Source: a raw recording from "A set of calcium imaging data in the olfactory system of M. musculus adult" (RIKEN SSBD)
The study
The authors use in vivo two-photon GCaMP imaging in adult mice to record olfactory sensory neurons, their axon terminals in glomeruli, and mitral/tufted cells, comparing activity during nasal airflow and during odors at several dilutions.

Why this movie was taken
It is one trial of a concentration series that includes amyl acetate, ethyl hexanoate and blank trials. The mouse is alive and tracheotomized, with artificial sniffing at one cycle per 0.6 s (inferred). The odor is ethyl hexanoate 1:900, inferred from the file label. GCaMP3 (brighter when calcium rises) is in mitral/tufted cells, probably dendrites in glomeruli (inferred). Both panels show the same 509 x 24 µm strip, 0.66 µm per pixel. Top: gray fluorescence, lightly smoothed. Bottom: dF/F against the mean of 48-53 s, blurred by 4 µm; black no change, red +30%, yellow +80%, white +150% or more, blue -25%, cyan -50%. The 207 frames, 0.106 s apart, each average 3 scans and cover 48.0 to 69.8 s of a 73 s recording. Stimulus times are not recorded; onset near 55 s is inferred from sampled trials of the series, and the offset is unknown. There is no breathing trace and no motion or bleaching correction, so shifts or drift can mimic dF/F changes.

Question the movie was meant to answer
Does mitral/tufted calcium change around odor delivery at this dilution, and if so where, when and in which direction, and is there any modulation at the sniff rhythm?

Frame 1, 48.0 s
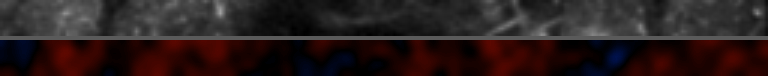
The strip crosses the superficial olfactory bulb of a living mouse, where mitral and tufted cells, the bulb's output neurons, probably spread their apical dendritic tufts into glomeruli. Finely mottled, GCaMP3-filled neuropil forms several patches separated by darker gaps, which fits neighbouring glomeruli, and a few thin oblique processes beside one patch are probably dendrites. From other work, each glomerulus collects axons of sensory neurons expressing one odorant receptor; their glutamate excites the tufts, while periglomerular and other interneurons inhibit them, so an odor can raise calcium in some glomeruli and lower it in others. Nasal airflow alone can also drive sensory neurons, partly mechanically, so output cells may follow the artificial sniff. The trial asks whether dilute ethyl hexanoate adds to, suppresses or reshapes that activity; at about six frames per cycle, GCaMP3 could report a sniff rhythm, though its slow decay blunts it.

For now the network is in its pre-odor state. Calcium signal sits slightly above the 48–53 s mean in most neuropil patches, with small dips elsewhere, and no glomerulus stands out as strongly active. This weak, shared elevation could be one phase of airflow-driven activity, but tissue movement or early bleaching could produce it too, and one frame cannot separate them.

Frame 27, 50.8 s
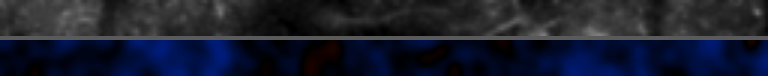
Before the expected odor onset, mitral/tufted cells already follow the artificial sniff. GCaMP3 signal swings about every 0.6 s, with troughs near 48.3, 49.0, 49.6, 50.1 and 50.8 s and peaks between them. The swings are only about ±4–7% around a flat mean, which argues against early bleaching, and no glomerulus breaks away as a sustained responder.

Neighbouring glomeruli mostly change together, but the patch beside the oblique processes peaks slightly later and varies more from cycle to cycle: about +14% at 48.6 s, +11% at 49.9 s, slightly below baseline at 50.3 s while the others are raised. In other work, odorless airflow entrains sensory axons, partly mechanically, and output cells lock to that rhythm (PMC7378796), so shared airflow drive with local differences in input fits. The dim gap cycles too, slightly earlier, perhaps with out-of-focus neuropil. Tissue movement probably adds little, because sharp landmarks shift by less than about 0.1 µm with the sniff, and the mouse breathes through its trachea rather than its nose.

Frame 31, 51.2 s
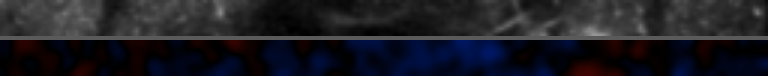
The network runs through one more sniff-length swing, still before the expected odor onset, continuing the steady rhythm of the preceding cycles. GCaMP3 signal starts below the mean in most patches, rises first at one end of the strip and in the dim middle region (50.9 s), reaches about +5–8% there and in the neighbouring glomerulus by 51.0 s, and is near or below baseline again by 51.2 s.

The patch beside the oblique processes lags, still at baseline when the others are raised and peaking about 0.1 s later. The same small lag was present in the earlier cycles. From other work, mitral and tufted cells prefer different phases of the sniff even without odor (PMC7378796), so airflow drive reaching these tufts at a different phase is plausible, and a single movement of the whole tissue would not readily delay one glomerulus.

The dim gap joins the rise, so some signal is probably diffuse or out of focus, but the landmarks hardly move.

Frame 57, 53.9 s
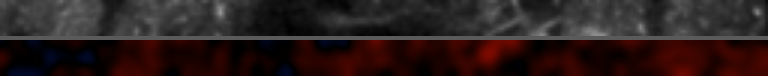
Mitral/tufted activity keeps the sniff rhythm and shows no odor-like step, but neighbouring glomeruli now differ more clearly. Four more cycles pass, with most patches raised near 51.6, 52.2, 52.8 and 53.4 s, low between, and weakly raised again by 53.9 s. The end glomerulus farthest from the oblique processes keeps its ripple but sinks on average, reaching about −10% at 53.7 s, with a sharp edge at its dark border, while its neighbour and the patch beside the processes still rise with each cycle.

That patch had been low at 52.1 s when the others were raised, then rose to about +8% at 52.9 s, so its own swings remain larger, later and less regular than the rest. A uniform brightness change cannot explain such opposite signs confined to glomerular borders. Different airflow input or local inhibition could, and the landmarks stay within a fraction of a micrometre, so uneven tissue movement is less likely.

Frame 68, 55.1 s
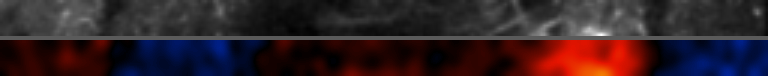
One glomerulus now breaks away from the shared rhythm, the first odor-like response in this trial and close to the inferred 55 s onset. All patches dip at 54.3 s and rise at 54.6 s, when the tufts beside the oblique processes reach about +17%. That is only just above their earlier sniff-locked peaks, so airflow alone could have produced it. When the other patches fall at 54.9 s these tufts stay slightly above the mean, then climb to about +30% at 55.1 s, strongest around a bright structure that is probably a dendrite or cell body.

Probably, sensory axons tuned to ethyl hexanoate release glutamate here, and depolarized tufts admit calcium through NMDA receptors and voltage-gated channels. Movement is a weaker explanation, since the raw GCaMP3 signal brightens within stable borders.

Two other glomeruli, one adjacent and one roughly 200 µm away across the dim region, sit at −6 to −8% at 55.1 s, when their rhythm should be carrying them up. The far end glomerulus does rise on time, so these two have missed an upswing.

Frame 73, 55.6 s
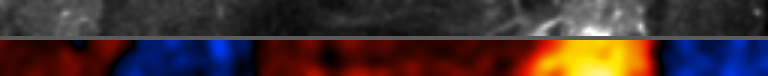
The responding glomerulus is now driven in pulses, each probably an odor-bearing sniff. Its tuft calcium peaks near +43% at 55.2 s, sags to about +27% by 55.4 s, then jumps to about +80% at 55.6 s. The second pulse follows by one sniff, so sensory axons probably release a new glutamate burst before calcium, and GCaMP3's slow signal, have cleared, and the pulses summate. The raw signal brightens across the whole tuft up to a fixed border, and the thick adjoining process brightens too, as expected if it belongs to the same output cells.

The adjacent glomerulus and the one across the dim region sink to −10 to −14%, below their earlier troughs, and their sniff swing flattens. Losing the swing as well as the mean suggests that airflow drive is being lost or inhibited, not that the tissue has drifted. The far end glomerulus and the dim region rise by about 8–9%. A blank-labelled trial of this strip shows a larger rise there, so this part may not reflect ethyl hexanoate.

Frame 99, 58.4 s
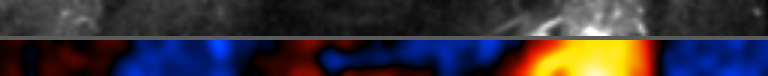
The responding glomerulus is strongly excited by every sniff, its pulses riding on a raised floor. Tuft calcium peaks at 55.7, 56.4, 56.9, 57.5 and 58.1 s, climbing from about +92% to +125%, while the troughs between rise from about +60% to +80%. Repeated odor-driven glutamate release with incomplete GCaMP3 decay probably builds this floor without fusing the pulses. They arrive about 0.1 s earlier in the cycle than this patch's pre-odor ripple. In other work, excited mitral cells also advance their sniff phase (PMC7378796).

The two low glomeruli hold at −11 to −15%, and their sniff swing shrinks from about ±6–7% to about ±1%. Landmarks stay put and a compact bright spot in the adjacent glomerulus keeps its contrast, so a focus shift is a poor explanation. Mitral/tufted suppression usually comes with reduced glutamate input (PMC8059884), so lost airflow drive is likelier than lateral inhibition.

The far end glomerulus eases from +12% to about +3%, and the dim region slides gradually from +9% to near baseline, lowest beside the responder.

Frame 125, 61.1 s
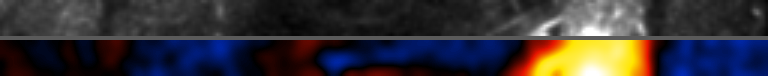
The responding glomerulus holds its strong, sniff-locked excitation about six seconds after onset. Five more pulses peak near 58.7, 59.3, 60.0, 60.5 and 61.1 s, at about +120% falling slowly to +103%, with troughs near +70–80% and the dendrite-like core reaching about +130%. Glutamate input therefore probably continues with each sniff. The cycle-averaged level drops by less than a tenth from its maximum, so adaptation is slight, and there is no clear sign of odor offset.

The two low glomeruli part company. The one across the dim region still sits below baseline, but its sniff swing regrows to nearly ±4%, with peaks lifting to about −5%, so airflow drive is returning there while odor still excites the responder. The adjacent one stays flat near −13%.

The dim region beside the active glomerulus deepens to about −9%, and its curved process loses more than half its contrast. A focus shift could do this, but sharp landmarks elsewhere are unchanged, so a suppressed dendrite is plausible.

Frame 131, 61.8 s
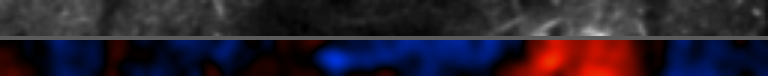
The responding glomerulus is now losing its excitation, probably because ethyl hexanoate has stopped arriving. Its tuft calcium falls smoothly from about +100% at 61.1 s to near +20–25% at 61.8 s, fastest between 61.2 and 61.5 s, with no new pulse near 61.7 s where the rhythm would predict one. Sensory glutamate release has probably dropped and the tufts are clearing calcium, while GCaMP3's own decay helps set the slope, a time constant of roughly 0.4 s. Adaptation is less likely after such a steady plateau, and landmarks stay in place. The edge facing the adjacent low glomerulus nears +10% first; the core and process side stay higher.

As the odor pulse fails, both low glomeruli regain a clear sniff swing. The one across the dim region climbs from −16% at 61.4 s to −3% at 61.8 s, and the adjacent one, flat throughout the odor, climbs from −14% to −6%. Airflow drive is therefore returning to them as odor leaves. The far end glomerulus also dips and partly recovers. The dim region stays low.

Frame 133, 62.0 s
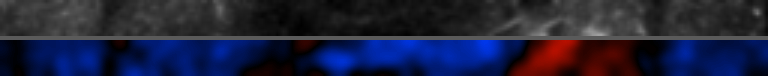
The responding glomerulus keeps returning toward rest, with no new odor pulse: its tuft calcium drops from about +23% to +8% around the dendrite-like core, while the process side stays near +15–20%. Without renewed glutamate release, pumps and exchangers are probably clearing the remaining calcium. The core, strongest during the odor, now falls faster than the process side; different clearance in thick and thin dendrites or in different cell types could explain this.

The core's fall continues the same gradual decay, but a strip-wide dip adds to it. The far end glomerulus, both low glomeruli and the dim region all sink to about −8 to −10% together. The far end and its neighbour last dipped near 61.4–61.5 s, about one sniff earlier, which suits continuing airflow without odor. This dip is therefore the trough of the sniff cycle, not evidence of new inhibition.

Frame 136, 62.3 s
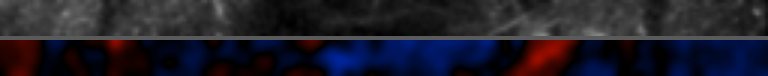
The responding glomerulus has nearly finished its odor response: tuft calcium around the core falls to baseline by 62.1 s and sits slightly below it at 62.2–62.3 s. The core keeps low while the far end glomerulus and its low neighbour climb, so odor drive has probably ended there and calcium is cleared. A brief undershoot from lingering inhibition or reduced sensory input is possible, but it is still too small to claim. The process side stays near +15–20% as an oblique band along the thin processes; slower clearance in those dendrites fits, because the landmarks have shifted far too little to produce it.

The shared dip bottoms near 62.1 s, about one sniff after the 61.4–61.5 s trough, then reverses. The far end rises just above baseline and its neighbour climbs from −13% to about −1%, which fits airflow drive re-emerging and suppression easing. The dim region and the adjacent low glomerulus recover less, each to about −6%.

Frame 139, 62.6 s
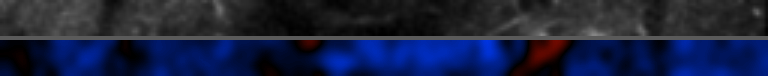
The strip runs through another brief rise and fall that fits one sniff without odor, and the responding glomerulus shows no new pulse. The far end glomerulus is fading by 62.4 s, when its low neighbour peaks just above baseline; both then fall to about −7 to −8% by 62.6 s. Troughs near 61.4–61.5, 62.1 and now 62.6–62.7 s lie one sniff apart, continuing the rhythm seen before odor. The neighbour's brief return above baseline suggests that any odor-evoked suppression there is lifting, rather than locking its tufts low.

Airflow-driven input through sensory axons probably paces this rhythm. The dim region and the adjacent glomerulus sink as well, to about −11 to −12%. In the dim region, a small absolute loss gives a large fractional dip, and out-of-focus neuropil may contribute.

In the responder, the core continues to about −9%, while the oblique band on the process side narrows and weakens towards +10%, consistent with slow residual calcium clearance.

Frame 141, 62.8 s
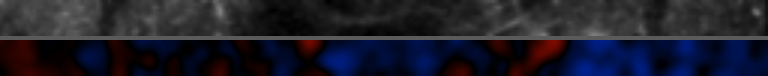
The next sniff-length upswing begins, again without an odor pulse in the responding glomerulus. Calcium signal stays low almost everywhere through 62.7 s, then rises within about 0.1 s: the far end glomerulus climbs just above baseline, its low neighbour becomes a mosaic around baseline, and the dim region loses much of its deficit. The previous upswing began near 62.2–62.3 s, so the roughly 0.6 s spacing again suits the artificial sniff. The neighbour's second return towards baseline also argues against persistent inhibition there.

The responder's core stays near −10%, and the adjacent glomerulus recovers only to −6%. The core may follow later, as it did before odor, or still be under weak inhibition or reduced airflow input.

A faint curved process in the dim region brightens with the signal around it, in proportion, as shared activity would make it do; this is not good evidence of refocusing. The oblique band holds near +9%, with a slight lift that rides on the shared upswing.

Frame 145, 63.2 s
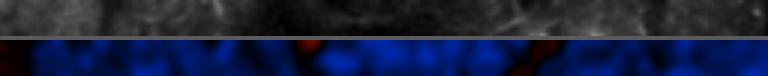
The network completes another sniff-length rise and fall, with no odor pulse in the responding glomerulus. The far end glomerulus and its low neighbour rise together above baseline at 62.9 s. The neighbour stays raised at 63.0 s, its clearest return since the odor, so its tufts are no longer held low. The responder's core and the adjacent glomerulus only approach baseline, most closely at 63.0 s, about 0.1 s after the far end peaks. For the core this repeats its pre-odor lag, which held cycle after cycle, so a glomerulus-specific sniff phase is the simplest explanation.

By 63.1–63.2 s nearly all the neuropil has fallen below baseline, about one sniff after the 62.6–62.7 s trough, as airflow drive wanes. The decline takes about 0.3 s, which airflow-paced input followed by GCaMP3 decay can produce, with diffuse signal adding to it in the dim region.

The oblique band holds near +9%, then weakens to about +2%: its residual calcium is probably nearly cleared, although the strip-wide dip exaggerates the loss.

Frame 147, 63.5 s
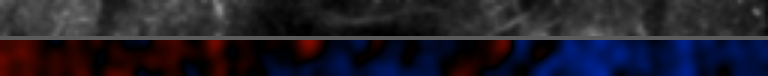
The network enters its next sniff-length upswing, still without an odor pulse in the responding glomerulus. Calcium signal barely recovers by 63.3 s; then, by 63.5 s, the far end glomerulus and its low neighbour rise about 3–5% above the mean. Earlier upswings began near 62.2–62.3 and 62.8 s, so this third one keeps the artificial sniff's spacing. Airflow-evoked glutamate release probably drives it, and the neighbour's repeated return above baseline makes lingering suppression there unlikely.

The responder's core stays near −12%, and the adjacent glomerulus climbs only to −7%, so the spatial difference recurs. A later sniff phase, residual inhibition or weakened sensory input could explain it. The dim region recovers too, its curved process brightening with it.

The oblique band shrinks to a faint spot near baseline despite the upswing elsewhere, consistent with nearly complete calcium clearance. A raised patch appears instead on the neighbouring oblique process, which follows the shared sniff swing.

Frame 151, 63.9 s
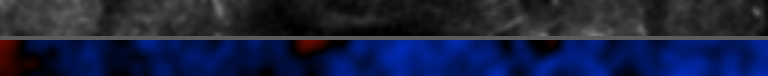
The network completes another sniff-length rise and fall without odor drive. The far end glomerulus and its low neighbour peak near 63.6 s, at about +8–9%, after peaks near 62.3–62.4 and 62.9 s, so three upswings now keep the 0.6 s artificial sniff. Calcium signal in the far end starts falling by 63.7 s, while its neighbour's tufts stay raised until then; both are below baseline by 63.9 s. This roughly 0.3 s decline, like the previous one, suits waning airflow-evoked glutamate release.

The adjacent glomerulus also swings, from −11% up to about −5% at 63.6 s, so it follows the sniff around a lowered mean. The responder's core barely responds, rising only to −10%, short of the −5% it reached at 63.0 s. Weakened sensory input or lingering inhibition could flatten it; bleaching alone would lower its level without removing its swing. The oblique band fades to a trace by 63.8 s, so its residual calcium is probably cleared.

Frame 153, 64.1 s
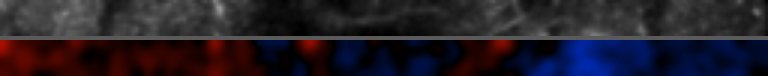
The network starts its fourth sniff-length upswing since the odor response ended, again without an odor pulse in the responding glomerulus. Calcium signal rises first at the outer edge of the far end glomerulus, then by 64.1 s across that glomerulus and its low neighbour, to about +6–7%. Upswings near 62.2–62.3, 62.8, 63.5 and now 64.1 s keep the artificial sniff's spacing, so airflow-evoked glutamate release probably drives them, and the dim region's curved process brightens along with its surroundings.

The responder's core now separates from the adjacent glomerulus: it dips to about −15% at 64.0 s and stays there, while its neighbour climbs from −11% to −5%. Uniform bleaching cannot explain this difference; a later sniff phase, post-odor inhibition or weakened airflow input from adapted sensory axons could.

A raised patch reappears along the neighbouring oblique process, which cycles with the sniff. It lies outside the oblique band, which stays at or just below baseline, so it says little about the responder's residual calcium.

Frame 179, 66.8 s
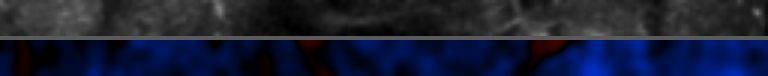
The odor-responding glomerulus stays depressed while the rest of the strip keeps cycling, with no new odor pulse. Calcium signal in the far end glomerulus and its low neighbour peaks near 64.1, 64.7, 65.4, 65.9 and 66.5 s and is low again by 66.8 s, a regular 0.6 s rhythm of the same size as before odor. Airflow-evoked glutamate release therefore appears fully restored there.

The dim region follows, and climbs above baseline at the 65.9 and 66.5 s peaks, so its deficit was reversible.

The responder's core cycles only between about −7% and −17%, three to five seconds after its response ended, and its sniff swing is roughly half its pre-odor size. Bleaching would lower the level but should not halve the fractional swing, so lingering inhibition or weakened airflow input from adapted sensory axons is more plausible. The adjacent glomerulus is also low, but its swings reach −5% and then −2%, and they are growing. The oblique band begins to rise again late in this interval, to about +8% at 66.6 s.

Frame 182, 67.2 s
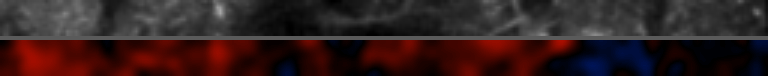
The network makes its broadest upswing since the odor response ended, again without an odor pulse. Calcium signal rises first at the far end glomerulus's outer edge and near the oblique processes (66.9 s), then spreads through its low neighbour and the dim region by 67.0 s, reaching roughly +10–13% in the two far glomeruli by 67.2 s. That lies six sniffs after the 63.6 s peak, so the artificial-sniff rhythm persists. Airflow-evoked glutamate release probably drives it; the dim region rises only about half as much, and its curved process brightens in proportion, as diffuse or shared activity would.

The responder's core lags: still near −12% at 67.0 s, it rises to about −4% by 67.2 s, as the adjacent glomerulus reaches baseline. Its deficit varies with the cycle, making fixed bleaching alone a poorer explanation. A later sniff phase explains the lag, as before odor, while weak residual inhibition or adapted sensory input could explain the lowered level.

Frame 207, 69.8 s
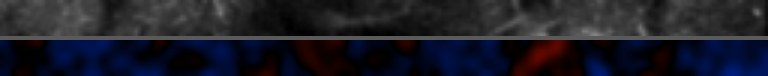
The network ends the trial cycling with the artificial sniff and shows no renewed odor response. Four more peaks pass near 67.7, 68.3, 69.0 and 69.5 s, with the far glomeruli reaching about +7–13% and falling to or below baseline between, and the last trough arrives at 69.8 s. Airflow-evoked glutamate release probably drives this rhythm, as before odor.

The adjacent glomerulus rises above baseline from 67.7 s and reaches +7% by 68.4–69.0 s, so its deficit was reversible, as returning airflow drive or fading inhibition would predict. The responder's core stays at −5 to −12% until it briefly reaches +3% at 69.7 s, just after the others peak. Its recovery is therefore the slowest, with the same late sniff phase as before odor.

The oblique band returns to about +14%. The processes have shifted sideways by only about 0.3 µm, too little to cause it; a slow change in depth or renewed calcium in these dendrites remains possible.

Overall, one glomerulus gave a strong, selective, sniff-locked response of about six seconds, while two others lost their sniff rhythm and fell below baseline.

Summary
Mitral and tufted cells read out glomeruli, where sensory axons excite their dendritic tufts and interneurons inhibit them. From 48 to about 54.9 s, GCaMP3 signal in all probable glomeruli swung by about ±4–7% with each 0.6 s artificial sniff. At 55.1 s one glomerulus, beside the oblique processes, broke away. Its tuft calcium rose in one pulse per sniff, about +43% at 55.2 s, +92% at 55.7 s, then peaks of +103–125% with troughs near +70–80% until 61.1 s. Repeated odor-driven glutamate release, faster than calcium and GCaMP3 could recover, probably built this level. As it rose, two other glomeruli fell to about −12% and almost lost their sniff swing. The far end glomerulus and dim region rose only about 10%, then faded. From 61.2 s the response decayed with a time constant near 0.4 s and reached baseline at its core by about 62.1 s, probably because odor input ended. Sniff-locked swings then continued to 69.8 s. The responder's core stayed near −10% for several seconds; the glomerulus across the dim region recovered by 62.4–63.0 s, the adjacent one by 67.7–68.5 s.

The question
Largely answered. Excitation is clear: one glomerulus responds from about 55 to 61 s (55.6 s against 48.0 and 62.3 s), brightening within stable borders. The same glomerulus responds similarly at 1:300 and not in a blank-labelled trial, which supports ethyl hexanoate as the cause, although stimulus times are inferred. Decreases are also clear (55.6–61 s). Both low glomeruli repeat at 1:300; in the blank-labelled trial one shows no decrease, while the adjacent one falls about half as much and keeps its rhythm. That trial also shows a larger far-end and dim-region rise, so those changes are not specific to this odor. Sniff modulation is present throughout at 0.6 s: about ±5% before odor and ±23% during it in the responder, and nearly abolished in the suppressed glomeruli at 56–58 s. Sharp landmarks move by less than about 0.1 µm with the sniff, so the rhythm is mostly neural, though diffuse signal and small movements may add to it.

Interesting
1. The responder keeps a separate pulse for every sniff, with under a tenth decline over the plateau, and its pulses come about 0.1 s earlier in the cycle than its pre-odor ripple. Its output cells may resist adaptation and advance their phase, as excited mitral cells do in other work (PMC7378796). Confidence is moderate; record airflow and image sensory terminals and tufts together with a faster indicator.

2. The two suppressed glomeruli lose their sniff swing along with their mean, and regain it at different times, one during the odor and the adjacent one only as the odor response ends. Loss of airflow-driven glutamate input may matter more than lateral inhibition, since suppressed output cells usually show reduced glutamate input (PMC8059884). In amyl acetate trials the adjacent glomerulus is suppressed even though the responder is not excited, so an active neighbour is not required. Confidence is moderate; image glutamate and sensory terminals, and silence local interneurons.

3. After odor, the responder's core sits near −10% and its sniff swing is about half its former size for several seconds, also at 1:300 but not in the blank-labelled trial. Adapted sensory axons or residual inhibition could cause this; bleaching alone should not halve the swing. Confidence is moderate; add a calcium-independent reference and vary odor duration.

